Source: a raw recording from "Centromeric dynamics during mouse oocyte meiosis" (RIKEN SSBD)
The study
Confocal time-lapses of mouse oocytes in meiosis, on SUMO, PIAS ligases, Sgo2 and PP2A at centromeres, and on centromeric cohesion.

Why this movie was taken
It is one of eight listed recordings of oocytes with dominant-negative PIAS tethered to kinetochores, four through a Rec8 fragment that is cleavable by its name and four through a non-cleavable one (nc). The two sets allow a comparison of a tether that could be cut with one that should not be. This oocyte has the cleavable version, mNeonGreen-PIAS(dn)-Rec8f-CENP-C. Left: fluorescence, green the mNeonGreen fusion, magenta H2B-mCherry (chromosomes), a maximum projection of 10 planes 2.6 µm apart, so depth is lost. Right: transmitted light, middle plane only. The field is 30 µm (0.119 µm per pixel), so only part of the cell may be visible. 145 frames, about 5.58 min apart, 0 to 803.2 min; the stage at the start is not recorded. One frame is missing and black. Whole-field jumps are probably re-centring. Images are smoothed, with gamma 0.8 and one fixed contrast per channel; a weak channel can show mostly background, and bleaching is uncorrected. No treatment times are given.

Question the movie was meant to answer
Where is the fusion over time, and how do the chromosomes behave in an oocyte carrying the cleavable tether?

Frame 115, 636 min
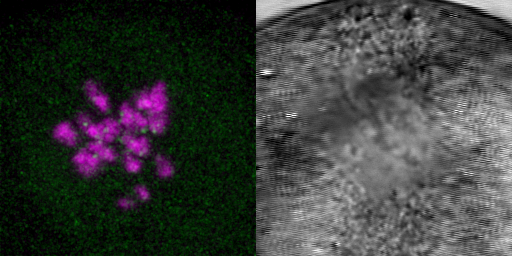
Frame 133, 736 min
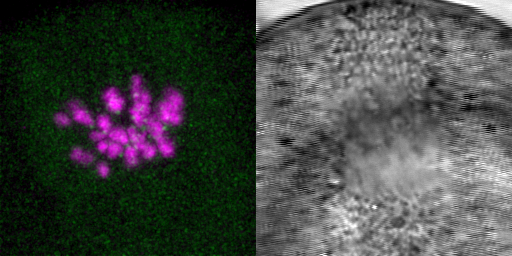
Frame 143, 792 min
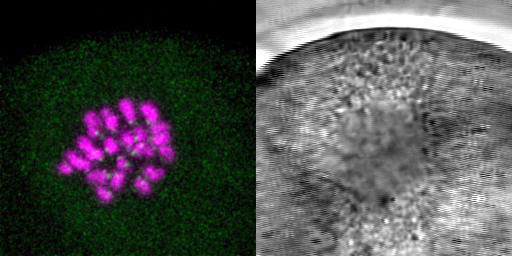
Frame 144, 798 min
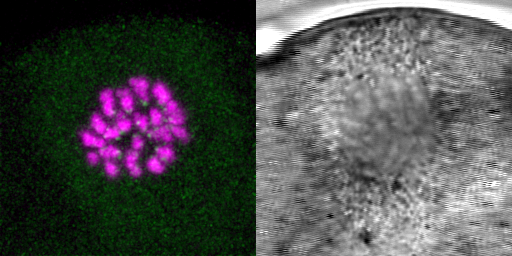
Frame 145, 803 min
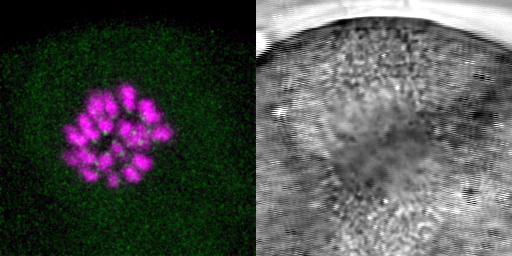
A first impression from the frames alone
Some small meiosis II outliers may be single chromatids rather than dyads. Seen: at 636-664 min two bodies stand apart, one a rod and the other clearly smaller and rounder. Small separate bodies recur at 731-753 and 775 min. The total stays near 20, so wholesale sister separation is not shown. Known: Sgo2-PP2A protects centromeric cohesin in meiosis I, so partial loss of protection would yield a few single chromatids, which align poorly in meiosis II. Inference: local PIAS inhibition could weaken cohesion at a few centromeres. This is the phenotype most relevant to the study and a rough body count would miss it. A tilted or small dyad, or one partly outside the sampled planes, would look the same.

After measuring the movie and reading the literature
Half-size chromosome bodies stray in one meiosis II egg
In this one mouse egg, small bodies with under half the DNA signal of an average chromosome repeatedly leave the meiosis II group; they look more like sister chromatids that separated too early than like small normal chromosomes, but that is not proven and its cause is untested.

First, what is missing. Sister kinetochores cannot be counted in these bodies, the original stacks are not available, and no oocyte without PIAS(dn) is in the set. So chromatid identity is inferred and the cause is untested.

After meiosis I a mouse egg should hold 20 dyads, each two joined sister chromatids. In this one oocyte small bodies do stray from the meiosis II group. At 636-675 min (frames 115-122) a rod and a smaller body lie below it, and small outliers return at 697-703, 720-736, about 759 and 775-786 min. They move in and out of the group, so they are not polar-body remains. The rod averages 0.77 of a mean dyad's H2B signal and is probably a whole dyad; the small bodies average 0.40. Their peak brightness overlaps, so defocus alone does not explain the difference.

Half a dyad is what one chromatid should hold, but the dyad of the smallest mouse chromosome should hold 0.46. One such body is ordinary. The test is the second-smallest body, which should be near 0.69. Across all usable frames and four segmentation settings it is 0.60-0.65 in the clean cleavable oocyte L51, but 0.39-0.52 here, and below 0.5 in 47-94% of frames against 0-7%. This favours at least one single chromatid, which I put at about 0.6. Against it, the body count does not exceed 20, this group is more crowded than L51, the gap narrows at the coarsest setting, and size noise near 40% would remove the argument. Measured noise is 14-18%, but only on isolated bodies. It is also one oocyte against one.

The maximum projection could contribute: overlap hides signal and splits or merges bodies, and planes 2.6 µm apart can dim a body. It does not create the isolated outliers, which stand clear of the group.

Small bodies occur in 3 of 4 testable other movies: many in non-cleavable L6 (111 of 210 isolated bodies below 0.6), some in non-cleavable L3 and cleavable L27, none in cleavable L51. L30 was not testable.

Young control eggs also show premature sister separation, in about 8% (PMC5454377). The likely source paper, Ding et al. 2018, was not read; it is cited as showing that SUMO and PIAS maintain pericentromeric cohesin after anaphase I (PMC12436617). A few single chromatids would be a mild instance of that. Low novelty; spreads or the stacks would settle it.

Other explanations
1) Whole small dyads (chromosome 19 or 18) aligning late: about 0.2. One such body is expected in any egg and a single small body at 0.40 fits chromosome 19. Against: the second small body and the L51 comparison. 
2) Overlap, tilt or splitting by the segmentation: about 0.15 as sole cause. For: this group is more crowded than L51; the smallest size depends on the setting, and the difference shrinks at the coarsest one (8/17 frames). Against: isolated bodies need no splitting and measure 0.40. 
3) Polar-body material: below 0.05. It is seen at 97-105, but later bodies join the group. 
4) If chromatids, spontaneous loss rather than the tether: not excluded; 8% of young control eggs show premature separation (PMC5454377).

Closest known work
Nearest opened: PMC12436617 (passages): cites Ding 2018 for SUMO/PIAS in cohesion maintenance and reports single chromatids at meiosis I exit with separase that resists cyclin B1 inhibition; same event, different cause. PMC5454377 (passages): premature sister separation in 8% of young and 63% of old mouse eggs; same event, no SUMO manipulation. PMC8629431 (passages): single chromatids after meiosis I without centromeric Rec8, one or two per oocyte in Mlh1-/-; same scale, different perturbation. PMC8013787 (passages): deprotection mechanism, no match. PMC8094117 (abstract only): yeast Sgo1 SUMOylation. Left as possibly new: only that low-level loss may occur with a tether cleavable by name.

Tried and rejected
Could not be done: counting kinetochores per body (green near background) and H2B per body in the original z-stacks (only projections available). Came out uninformative: body count (17-26 by setting); green loss as a sign of cutting, which falls through meiosis I in all five movies scored with bleaching uncorrected and does not separate the constructs; a body between the sets in anaphase I at frame 79, which cannot be followed. Dropped: the first comparison with selected L51 frames, where other L51 frames went as low as 0.29-0.35.

